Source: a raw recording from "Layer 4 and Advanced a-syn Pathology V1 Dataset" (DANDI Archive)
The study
Alpha-synuclein preformed fibrils, which seed Lewy-like aggregates, were injected into mouse primary visual cortex (V1), and neuronal calcium was imaged there in vivo, in layer 4 at 3-6 months and in another line at 11-13 months after injection.

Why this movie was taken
It is one of many recordings collected to follow V1 activity after injection. It is a spontaneous activity run in a live Scnn1a-Cre:GCaMP8s mouse, 4 months after injection; the file does not say whether this mouse received fibrils or was a control. Two-photon imaging shows GCaMP8s, a calcium indicator targeted mainly to layer 4 excitatory neurons; it brightens when they fire and does not label aggregates. Left: fluorescence. Right: same field, rise above each pixel's 30th percentile in this clip, 0% (black) to +125% (white); fine speckle is noise, embossed edges are tissue motion. The clip is an excerpt (raw frames 967-1566 of 3000, 10 per second), averaged in fours to 150 frames 0.4 s apart, 0-59.6 s, rigidly aligned and smoothed, so brief events are blunted. No bleaching correction; scale not recorded.

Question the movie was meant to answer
Which cells in this field change their calcium signal during spontaneous activity, when, and do they change together or separately?

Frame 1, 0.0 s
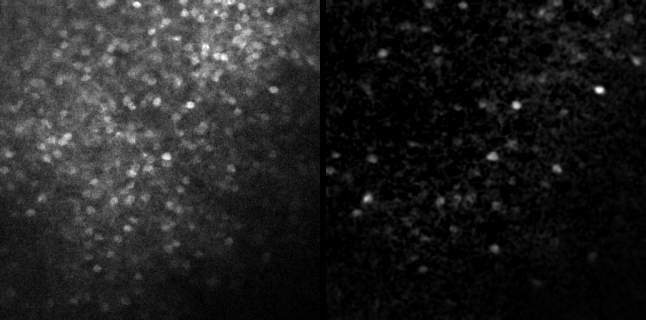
The tissue is visual cortex of a living mouse, where layer 4 excitatory neurons receive thalamic input, excite one another, are restrained by local interneurons and pass activity mainly to layer 2/3. When such a neuron fires, calcium enters through voltage-gated channels and binds GCaMP8s, so its soma brightens, then fades as calcium is cleared and the indicator releases it. Without a stimulus protocol, firing should reflect ongoing thalamic drive, recurrent input and the animal's arousal. The run asks whether these cells fire singly or in groups; alpha-synuclein aggregates could alter this by disturbing synapses, but this animal's treatment is unknown and aggregates are unlabelled.

At the start, the network is sparsely active. Well over a hundred somata are visible within a haze that is probably neuropil and out-of-focus cells, yet only about a dozen stand clearly above their own low-signal level. These cells are scattered, with quiet neighbours between them, so there is no field-wide burst now. Resting brightness is a poor guide to firing: many bright somata in the densely labelled region show little rise, and probably differ in expression or focus. A single frame cannot tell whether the active cells began firing together or are at different stages of separate transients.

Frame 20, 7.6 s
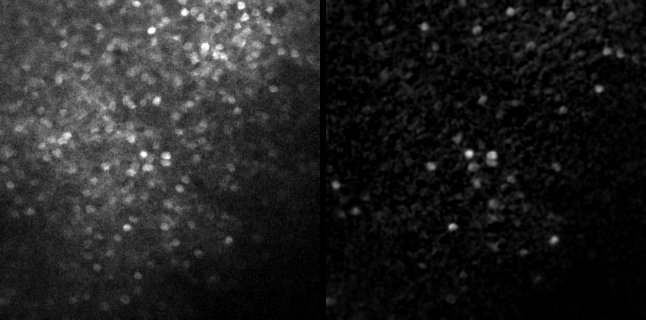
Activity passes from one set of layer 4 neurons to another, with one moment of broader recruitment near 3 s. One neuron, already active at the start, dips, flares at 2.0–2.4 s and is nearly back to its low level by 5.2 s, as expected when a second burst of spikes is followed by calcium clearance. Another, near the sparsely labelled side, fades from its early peak by 4.4 s and then partly recovers.

Meanwhile a local group in the middle of the field becomes active in a staggered order: one cell by 2.4 s, several more by 3.2–4.0 s, and another strongly by 5.2 s, which stays bright to 7.6 s. At 3.2 s cells in this group and just beyond it peak together, and the number of strongly raised somata nearly doubles for one sample while diffuse signal rises around them. The tissue pattern does not shift unusually then, so a brief input reaching both neuropil and somata is plausible. Elsewhere in mouse cortex GCaMP8s falls by half in about 0.2 s (PMC10060165), so cells that stay bright for seconds probably keep firing repeatedly. Their overlapping but unequal timing suggests shared thalamic or recurrent input, though independent firing by neighbours remains possible. Tissue motion at 7.6 s makes faint rises in the densely labelled region unreliable.

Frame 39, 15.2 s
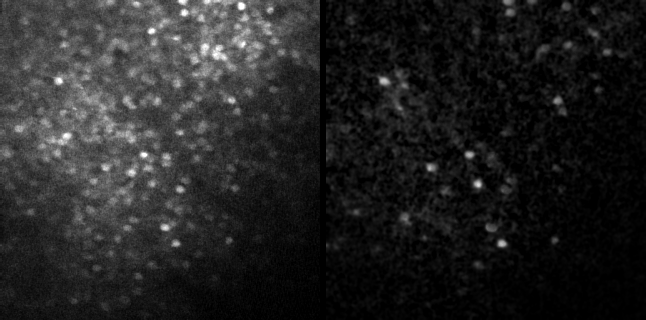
The central group of layer 4 neurons comes apart as its members follow different time courses. One cell climbs to its peak at 9.6–10.0 s, then weakens but stays raised. In the adjacent pair, one cell drops by 8.4 s while its partner rises briefly at 8.8 and 9.6 s; both are low by 11.6 s and recover only partly and briefly at 12.4–13.2 s. A neighbour that was modest at 7.6 s peaks near 10.4 s, stays raised and is the brightest of the group by 13.6–14.0 s. These neurons probably share some excitatory drive, yet each seems to turn it into spikes at its own times, through different inputs, inhibition or excitability.

Elsewhere, a distant neuron bursts at 12.8 s, dims by 14.0 s and brightens again at 15.2 s, so it probably fired again after calcium had partly cleared. Two cells in the dense tissue flare together at 13.2 s and fade over the next second, amid a brief diffuse rise that may be neuropil input. Two cells active at 7.6 s in the sparsely labelled region fade while others nearby light up by 15.2 s. The whole field then dims at 14.4 s, somata and background alike, and recovers within 0.4 s; a lull in shared input or a change in imaging conditions could cause it. There is still no population-wide burst.

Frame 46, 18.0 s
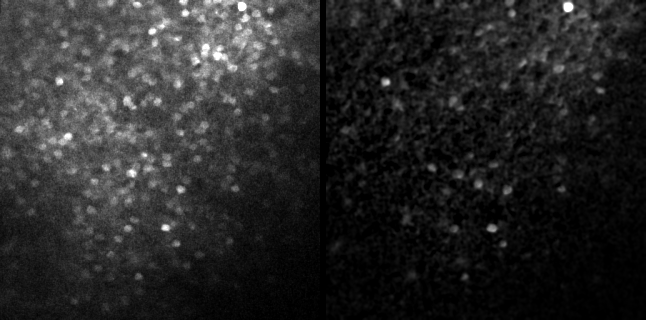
The central group of layer 4 neurons quiets while single cells elsewhere take over, so the set of active neurons keeps turning over. Two strongly raised central cells fade over about 2 s, as expected if spiking slows and calcium is cleared, although one recovers slightly at 18.0 s as a neighbour lights up. Just beyond them, two adjacent neurons move in opposite directions: one dims while the other holds and slightly strengthens. Different inputs or excitability could explain this, although a small depth change can also favour one of two neighbours lying at different depths.

The distant neuron that had restarted at 15.2 s reaches the strongest signal in the field at 16.0 s, then weakens by 17.2 s. A neuron at the edge of the densely labelled region climbs from a weak rise at 15.2 s, holds a plateau from 16.0 s and jumps to the display ceiling at 18.0 s, probably by repeated spiking that adds calcium faster than it is removed. Another, in sparser tissue, flares at 16.8–17.2 s and is falling by 18.0 s. At 18.0 s the background brightens by several percent, most in the dense tissue, and roughly twice as many somata are raised as one sample before. The tissue pattern hardly shifts, so this is probably real input to neuropil and many weakly responding cells rather than motion alone.

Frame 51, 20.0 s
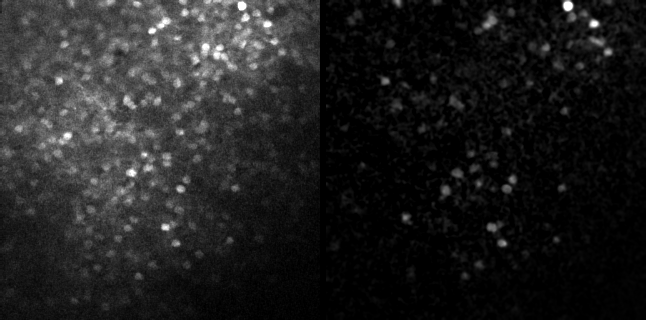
The network reaches its broadest recruitment so far, strongest in the densely labelled tissue. Somata raised above their low level climb from about 13 at 17.6 s to over 40 at 18.4 s, then fall to about 19 by 20.0 s. Background rises with them, about 18% in the dense tissue and half that or less elsewhere, so much of the weak somatic rise is shared with neuropil. The tissue pattern is steady at the onset, which favours a real wave of input to this layer over a focus shift; the embossing at 19.2 s is motion.

Beside the cell already strongest, which stays so, one neighbour jumps at 18.4 s and remains strong to 20.0 s, while two or three others peak at 18.4–18.8 s and weaken. Their close onsets suggest shared thalamic or recurrent excitation, but only some appear to keep spiking. An adjacent pair between this cluster and the central group peaks at 18.4–18.8 s and fades, as does a distant neuron after 18.4 s. The central group, which seemed to be quieting, regains activity through different members: one steadily active cell is joined by its neighbour from about 19.2 s, and another strengthens by 20.0 s. Even at the peak, most visible somata stay quiet.

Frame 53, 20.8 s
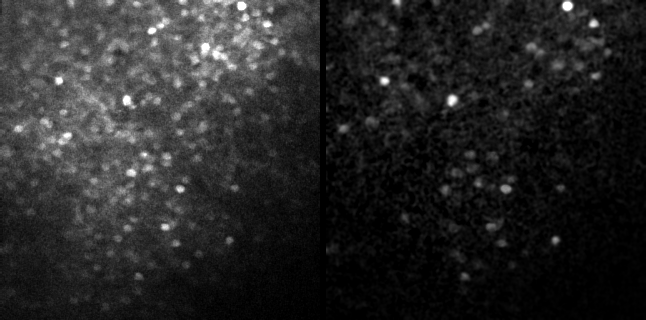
Two well-separated layer 4 neurons ramp up together, and both had been active in the wave at 18.4–18.8 s and dimmed since. One, weakly raised at 20.0 s, brightens at 20.4 s and is among the strongest cells by 20.8 s; the other, the distant neuron that has fired repeatedly, climbs over the same steps. Rising over two successive samples suggests a train of spikes adding calcium faster than it is cleared. Many quiet somata lie between them, so their repeated joint rise suggests an input that skips their neighbours, though two coincidences cannot prove it. A third neuron, far off in sparse tissue, also strengthens.

The cluster recruited at 18.4–18.8 s breaks up: its strongest cell and one close neighbour stay high while the others are weak by 20.4 s, so joint onset did not mean joint duration. In the central group, one cell recovers and strengthens as its adjacent partner and most other members weaken, so drive or inhibition probably differs between them. A diffuse rise returns at 20.8 s, again strongest in the dense tissue and without an unusual shift of the tissue pattern, and the number of raised somata increases from about 16 to 26. This looks like a smaller second wave of neuropil input.

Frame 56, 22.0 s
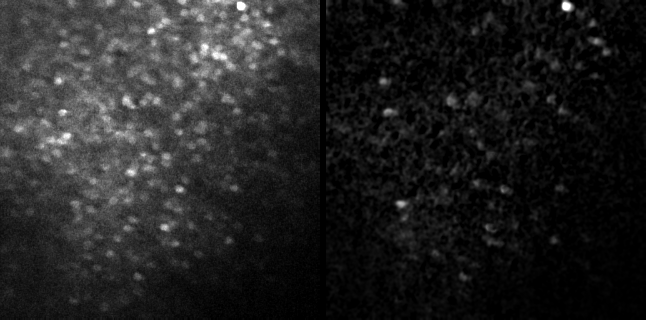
Many layer 4 neurons stay active at 21.2 s and then fade by 22.0 s, but tissue motion means that not all of this can be read as silence. The two separated neurons that ramped up together decline within one sample of each other: one has clearly dropped by 21.2 s, before the strong embossing, while the other is still high then and falls at 21.6 s. Their shared rise is therefore followed by a nearly shared end, which fits a common input fading, with small differences in spiking or clearance. In the central group, one neuron flares at 21.2 s while a nearby cell also strengthens, and both are weaker by 21.6 s, consistent with short bursts and calcium clearance.

At 21.6–22.0 s the tissue pattern changes sharply and many cells weaken together, the number raised falling from about 29 to 6, so a depth or lateral shift probably contributes. It could also explain some of the newcomers: an adjacent pair at the edge of the dense tissue at 21.6 s and two distant neurons at 22.0 s, although new spiking is possible. The persistently strongest neuron stays bright throughout, probably through continued firing.

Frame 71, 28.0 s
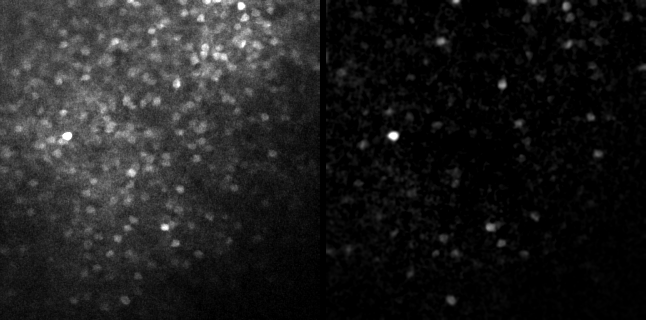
Scattered layer 4 neurons start almost together and then stop separately, while the longest-active cell finally winds down. Between 22.0 and 22.8 s four well-separated cells in sparser tissue brighten strongly. One is nearly gone by 23.6 s and another by 24.0 s, a third fades by about 24 s, and the fourth holds to 23.6 s and is still about half raised at 24.8 s. A common input could start them, and their unequal decays suggest spike trains of different length; the tissue was still shifting at 22.0 s, which may sharpen the onset.

Two close neighbours take turns: one fades by 24.0 s as the other rises, peaking at 24.4 s. In the dense tissue, a quiet neuron bursts from 24.4 to 25.2 s while the long-active one begins to decline after 24.8 s, probably because its sustained spiking slowed and clearance caught up.

A second abrupt exchange comes at 26.0 s: a neuron outside the dense region leaps to its peak within one sample, several scattered cells rise with it, and another begins a climb that makes it the strongest in the field by 26.8–27.2 s and holds to 28.0 s. Tissue texture changes unusually around 26.4 s, so a depth shift may reveal some of these cells, but continued climbing favours repeated spiking in the strongest. With little motion texture at 28.0 s, most somata still look quiet.

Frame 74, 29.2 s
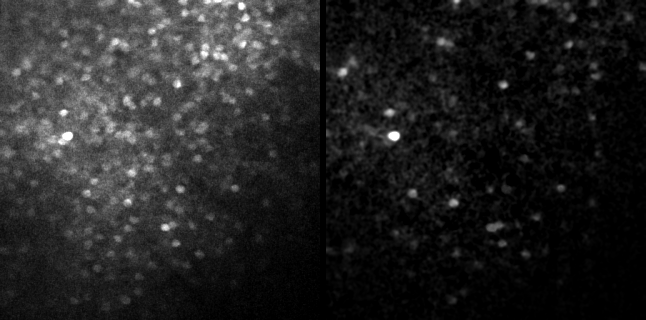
A new set of layer 4 neurons is recruited around one that keeps firing. The cell that became strongest at 27.2 s stays at the display's ceiling through 29.2 s, so continued spiking is likely, but whether it is still climbing cannot be judged. A close neighbour ramps up gradually from 28.0 s. A cell farther toward the field's edge starts at about the same time but climbs faster, is strong by 28.8 s and then levels off. Two more neurons emerge at 28.8 s and are clear by 29.2 s, when another appears far away in sparse tissue.

These staggered onsets fit a shared rise in excitatory drive that brings cells to threshold at different times. A diffuse rise on this side of the field from 28.8 s could be neuropil input, though a focus shift is possible. Meanwhile, two distant cells in sparse tissue fade almost completely by 29.2 s, probably because their spiking has stopped, so recruitment remains partial and local.

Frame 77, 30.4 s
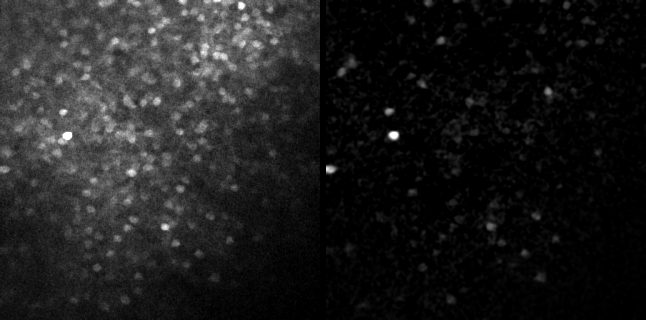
The recently recruited group of layer 4 neurons breaks up while one new cell fires strongly. A neuron cut by the field's edge, not visibly raised at 29.2 s, appears clearly at 29.6 s, is stronger by 30.0 s and remains high at 30.4 s, consistent with a burst of spikes.

The strongest neuron stays near the display ceiling, probably through continued firing, while its close neighbour holds to 30.0 s and has lost about a third of its signal by 30.4 s. The cell that had levelled off nearer the edge fades from 30.0 s, and the two neurons recruited last, at 28.8–29.2 s, are low again by 30.4 s. A neuron next to the dense tissue falls over 29.6–30.4 s until it is almost gone, so most of the recruited cells stop spiking within about a second while two outlast them.

The diffuse rise on this side of the field peaks at 29.6 s and is gone by 30.4 s. It appeared without an unusual shift of the tissue pattern, so neuropil input that subsides together with the recruited cells is the likelier reading. Several weak cells also exchange places in sparse tissue, where a small focus shift could contribute, but it would not readily explain the edge cell's surge.

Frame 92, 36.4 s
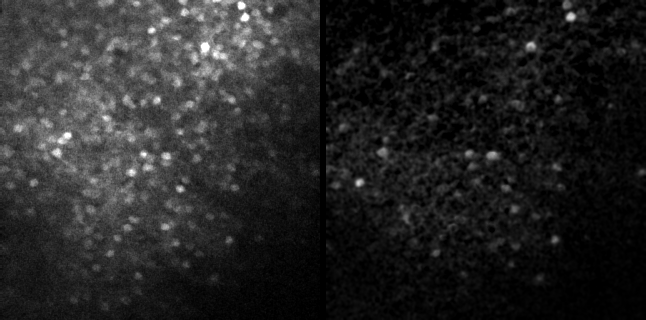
Sustained firing in one layer 4 neuron gives way to renewed activity in the central group. The long-dominant cell, at the display ceiling at 30.4 s, weakens sharply by 32.4 s and then declines slowly, as expected if spiking became sparser while calcium was cleared. Its partner is almost gone by 32.4 s, and the edge cell fades gradually. A third close neighbour strengthens by 36.4 s, so nearby cells do not share one time course.

By 32.4 s several central neurons are active, but with staggered timing. One stays raised to 36.4 s; another dims by 33.6 s as an adjacent cell turns on. In a nearby pair, the dominant member switches by 33.6 s. Shared excitation, gated by each cell's own inhibition or excitability, could explain this. Two separated neurons appear by 34.4 s and largely fade by 36.4 s, perhaps through common input or coincidence.

One cell in the dense tissue is strong by 35.2 s, and another joins by 36.4 s. Diffuse rises at 34.4 and 36.4 s may be neuropil activity or a focus shift, so they do not establish a population burst.

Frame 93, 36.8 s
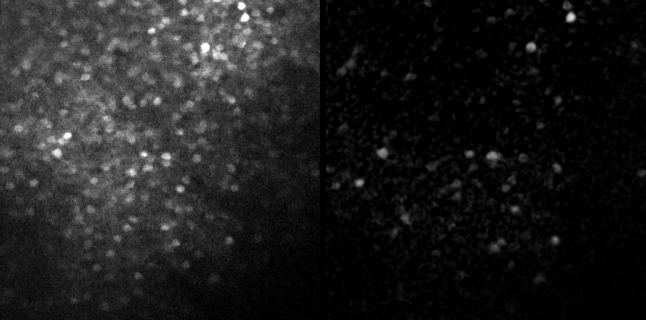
A diffuse signal collapses while the already active layer 4 neurons mostly carry on, so the background and the somata are not simply rising and falling together. The haze seen at 36.4 s fades one sample later by about a tenth of the fluorescence across the labelled field; the side that had been hazier keeps a faint remainder. The two raised cells in the dense tissue and the central pair change only modestly, and two neurons on the far side that lit up with the haze stay raised, so these cells probably keep spiking.

GCaMP8s falls by half in about 0.2 s in mouse cortex (PMC10060165), and neuropil signal in V1 is coherent over at least 200 µm (PMC5519560), so a shared neuropil input could end this widely and this fast. The tissue pattern shifts more as the haze appears than as it goes, which makes a focus change a weaker explanation for the collapse than for the onset, but does not exclude it.

Individual cells still diverge: a neuron on the far side of the central group holds or strengthens slightly while its close neighbour weakens. Two adjacent cells in sparser tissue, faint before, become clearer as a nearby one fades, but one sample cannot establish new firing.

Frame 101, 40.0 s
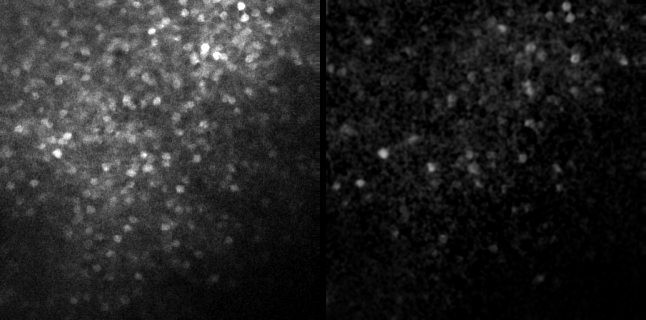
Activity moves from the central group of layer 4 neurons to one cell far from it and then to a few cells in and beside the dense tissue. The far cell, weakly raised at 37.2 s, is near the display ceiling by 38.0 s, holds to 38.8 s and is much dimmer by 39.6 s, consistent with a spike burst followed by calcium clearance; it strengthens again at 40.0 s, so it probably fired once more. A short process, probably a dendrite, shows beside it at 38.0 s.

In the dense tissue, one raised neuron is nearly gone by 38.0 s, while the other stays strong to 38.4 s and then fades slowly. As they decline, an elongated spot, probably two touching cells, and a separate neuron both brighten by 38.4 s and are strongest at 38.8 s, and the neuron that had dominated from 18 to 25 s becomes moderately active again. A local diffuse rise accompanies them, so shared input reaching both neuropil and somata is plausible. The central pair fades from 37.2 s, while a neighbour strengthens by 39.6 s.

At 40.0 s a wider haze appears, strongest in the dense tissue, and more somata are weakly raised. The tissue pattern does not shift unusually, so this is probably a real rise in neuropil input beginning there, although most somata have not joined it.

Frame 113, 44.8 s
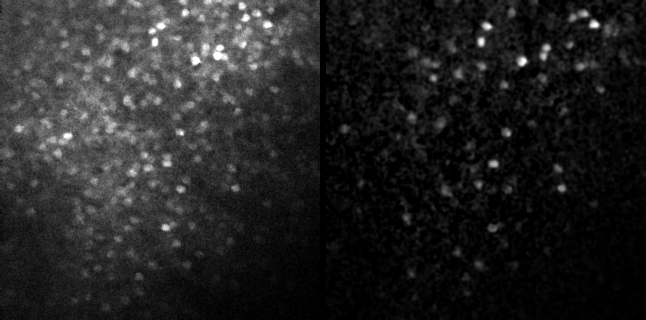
Firing shifts into the dense tissue, where layer 4 neurons are recruited one after another rather than together. One neuron reaches the display ceiling by 40.8 s, holds to about 42.4 s and then declines over several seconds, slowly enough that some spiking probably continues. The neuron touching it strengthens by 42.4 s as the first is about to weaken, and stays raised. A third, on the side toward the central group, climbs from 40.8 to 42.4 s and remains strong; its own neighbour follows over 42.4–43.6 s and keeps rising to 44.8 s. Another, between these pairs, surges from 44.0 s to become one of the strongest cells. A neuron near the field's edge, already moderately active from 40.8 s, also surges over 44.0–44.8 s.

The local haze peaks at 40.4 s, fades by 41.6 s and returns more weakly around 42.0–42.4 s, so waves of neuropil input overlap some of these onsets but do not match each cell's peak. The tissue pattern is unusually stable at the first wave, which argues against a focus shift there. Staggered recurrent excitation on top of shared input is plausible.

The far cell that burst at 38.0 s fades gradually after 40.4 s, while the central group regains activity through a neuron emerging at 43.2 s and another by 44.8 s. About twice as many somata are raised as at 39.2 s, yet most stay quiet.

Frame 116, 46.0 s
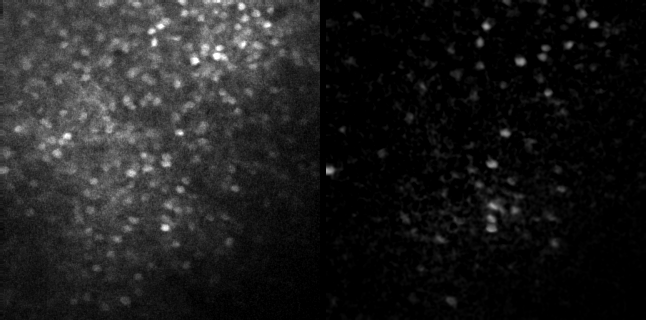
Recruitment peaks at 45.2 s, when nearly 40 layer 4 somata are raised, and then falls by more than half by 46.0 s as activity moves away from the dense tissue. A small local group beyond the central pair becomes active meanwhile. Around a cell already raised at 44.8 s, a faint diffuse signal appears at 45.2 s; several close neighbours become distinct by 45.6 s, and some are stronger at 46.0 s. This order fits shared input reaching neuropil and then driving cells to spike, but smeared somata at 46.0 s suggest that motion or a focus change also brings some cells into view.

In the dense tissue, the strongest neuron holds through 45.2 s and then halves by 46.0 s, as does the one near the field's edge, probably as spiking slows. One neighbour instead strengthens by 45.6 s, and another emerges nearby, so timing remains individual. The central pair peaks at 45.2 s and then loses about a third of its signal.

The neuron cut by the opposite edge, which burst at 29.6 s, starts to rise at 45.2 s and is strong by 45.6 s and at 46.0 s; this fits renewed firing, although tissue movement may help carry it into view. The loss of faint signal at 46.0 s spans the field, so it cannot all be read as silencing.

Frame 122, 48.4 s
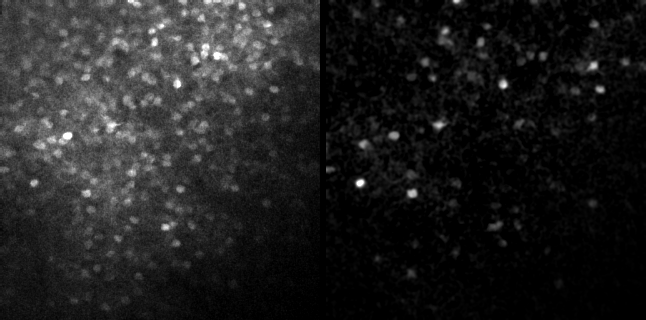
A new, widely scattered set of layer 4 neurons takes over as the central pair and the group beyond it fall quiet. Two well-separated cells, one between the central pair and the dense tissue and one far across the field, jump together at 46.8 s, approach the display ceiling by 47.2 s and stay strong to 48.4 s, probably by repeated spiking. Six or more others, including an elongated cell between them, also leave their low level at 46.8 s and strengthen over 46.8–48.4 s, one of them most steeply at 48.0–48.4 s. Several are cells that appeared together at 26.0 s, so a recurring group driven by a common input is plausible.

Focus offers a serious alternative. The texture of tissue that shows no transients changes at 46.8–47.2 s, keeps drifting through 48.4 s and comes to resemble that at 26–30 s, so the same cells may simply lie in the plane at both times, and slow drift could imitate their staggered climbs. The two strongest cells rise too steeply for a slow drift, although the sudden step in texture at 46.8 s could add to their jump. The neuron cut by the field's edge dims gradually after 46.4 s, which favours a real burst followed by calcium clearance. Faint haze at 48.0–48.4 s may be neuropil activity, but most somata remain quiet.

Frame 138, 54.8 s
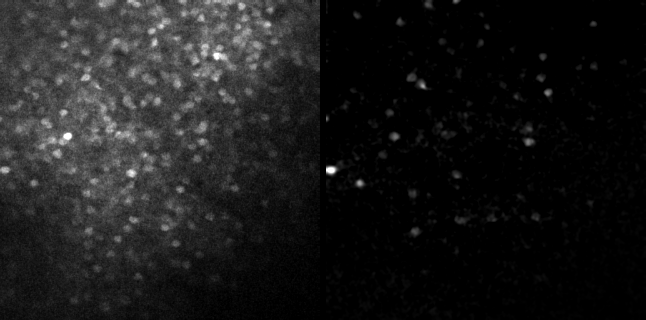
Strong firing is at its densest in this interval: about twenty layer 4 neurons are strongly raised near 50.0–50.4 s and nearly as many at 52.8 s, roughly three times the usual number, spread over the dense tissue and the scattered set from 46.8 s. The tissue pattern is unusually stable around 50 s, so bursts at this time are unlikely to come from focus, although the depth reached after 46.8 s may favour these cells. One neuron near the central group and another far from it flare at 50.4–50.8 s and lose more than half their signal within about 1.2 s, as expected of short bursts. In the dense tissue, some cells jump at 50.0 s and others not until 52.4–52.8 s, so shared drive still reaches members at different times. Diffuse rises at 50.4 and 52.8–53.2 s could be neuropil input.

The scattered set winds down on separate schedules. The far cell stays near the display ceiling to 51.6 s and then declines, while its partner nearer the dense tissue is weaker by 49.6 s, so shared onset did not mean shared duration. The elongated cell peaks again at 52.4 s and is almost gone by 54.8 s.

From 53.6 s most cells and the haze fade together as the tissue pattern changes, so a focus shift probably exaggerates the quiet. Against it, the edge-cut neuron climbs from 53.2 s to near the ceiling by 54.8 s, probably firing again, though motion could help bring it into view.

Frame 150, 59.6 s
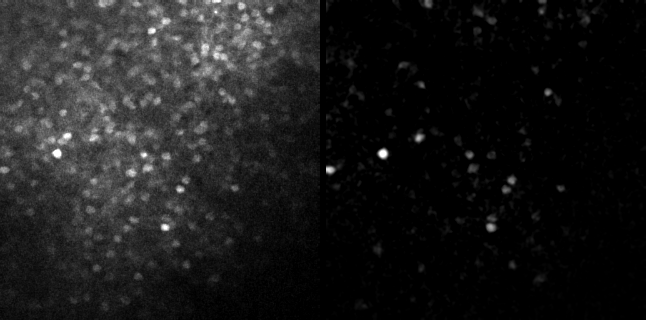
Firing shifts away from the dense tissue to a few layer 4 neurons that start separately, some as close neighbours taking turns. One neuron, faint at 54.8 s, rises by 55.6 s, is at the display ceiling by 56.4 s and stays near it to 59.6 s, probably by repeated spiking; the cell beside it fades meanwhile. Farther off, two touching neurons swap dominance: one is strong from 55.6 to 57.2 s, then weakens as its partner takes over by 58.0 s. A focus shift could favour one over the other, but recurrent excitation with separate inhibition would also fit. Several cells between them emerge over 57.2–58.0 s and persist, while the edge-cut neuron stays near the ceiling to 57.6 s, then weakens and briefly recovers at 59.2 s, consistent with slower, intermittent spiking.

Diffuse signal at 56.4–57.2 s is gone by 58.0 s without ending the strong somatic signals. Across the clip, activity is sparse at most times but not fully independent: recruitment swells near 18.4, 45.2 and 50.4 s without ever including most somata, so these are partial population events rather than a field-wide burst. Without known treatment or a control, this pattern cannot be linked to alpha-synuclein.

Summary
Layer 4 excitatory neurons combine thalamic input with recurrent excitation, and local inhibition limits how many fire. Calcium entering with spikes brightens GCaMP8s, and clearance dims it. Without a stimulus protocol, this network stayed sparse most of the time while its active members changed, with a few swells of partial recruitment. At 0 s about a dozen scattered neurons were raised among well over a hundred visible somata. A central group joined in staggered order (2.4–14.0 s), with a brief joint peak at 3.2 s. At 18.4 s over 40 somata were raised with a wave of background signal, strongest in the dense tissue; one cell there stayed strong until about 24.8 s, probably by repeated spiking. Scattered cells fired at 22.4–22.8 and from 26.0 s, then a few cells including an edge-cut one (27.2–30.4 s). Activity returned to central and dense-tissue cells (32.4–45.2 s), passed to a scattered set at 46.8 s, and was densest in strongly raised cells at 50.0–53.2 s. By 59.6 s a few separate cells dominated. Background rises with a stable tissue pattern are probably neuropil input; at 21.6–22.0, 46.8 and near 54 s motion or focus also contributed.

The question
The movie answers this partly. Active neurons include central cells (20.0 and 44.8 s), dense-tissue cells (20.0 s, again at 44.8 s), and the strong cell, its neighbour and the edge-cut cell opposite the dense tissue (30.4 s). The edge-cut cell is active again at 45.6 s and, beside a different dominant neuron, at 59.6 s. Most cells start and stop on their own schedules, but not independently. Trace correlation averages about 0.27 for touching or nearly touching cells and 0.05 for distant ones, against zero when traces are shifted in time. Joint activity at 18.4 s (about 44 raised) exceeds the largest chance peak expected (about 31), but not after local haze is discounted, so that swell is largely shared with neuropil. At 50.4 s about 20 strongly raised cells exceed chance (about 16), a modest excess that survives this correction. No burst includes most of the field. Four-frame averaging blunts brief events, overlapping light and focus can mimic joint changes, and shared input is not proven. Elsewhere, layer 2/3 of somatosensory cortex became more active and more synchronous nine months after striatal fibril injection (PMC8643497), but treatment here is unknown, so nothing can be linked to alpha-synuclein.

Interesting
First, neurons that start together often stop separately, as in the dense-tissue cluster after 18.8 s, the four scattered cells after 22.8 s and the distant pair after 46.8 s. Shared excitation may start firing while each cell's inhibition or excitability ends it. I am fairly confident of the pattern, not the cause. Spike inference at full frame rate and imaging with interneuron silencing would test it.

Second, activity may revisit recurring sets. The clearest case is a scattered set of at least six cells that steps up at 26.0 s and again at 46.8 s, more alike than almost any other two changes in the clip; several active positions also match between 20.0 and 44.8 s and between 30.4 and 59.6 s. These could be ensembles, but the texture of non-responding tissue also resembles itself at 26–30 and 47–53 s, so a return to the same focal depth could give the same result. Confidence in the recurrence is moderate, in an ensemble low. Volumetric imaging, a calcium-insensitive marker and shuffled-time statistics over the full recording would separate these.

Third, touching or close neurons sometimes swap dominance (24.0–24.4, 33.6 and 57.2–58.0 s). Local inhibition could produce this, as could focus or chance, and on average close cells are positively correlated. Confidence is low. Neuropil-corrected pairwise correlations and targeted single-cell photostimulation would test it.

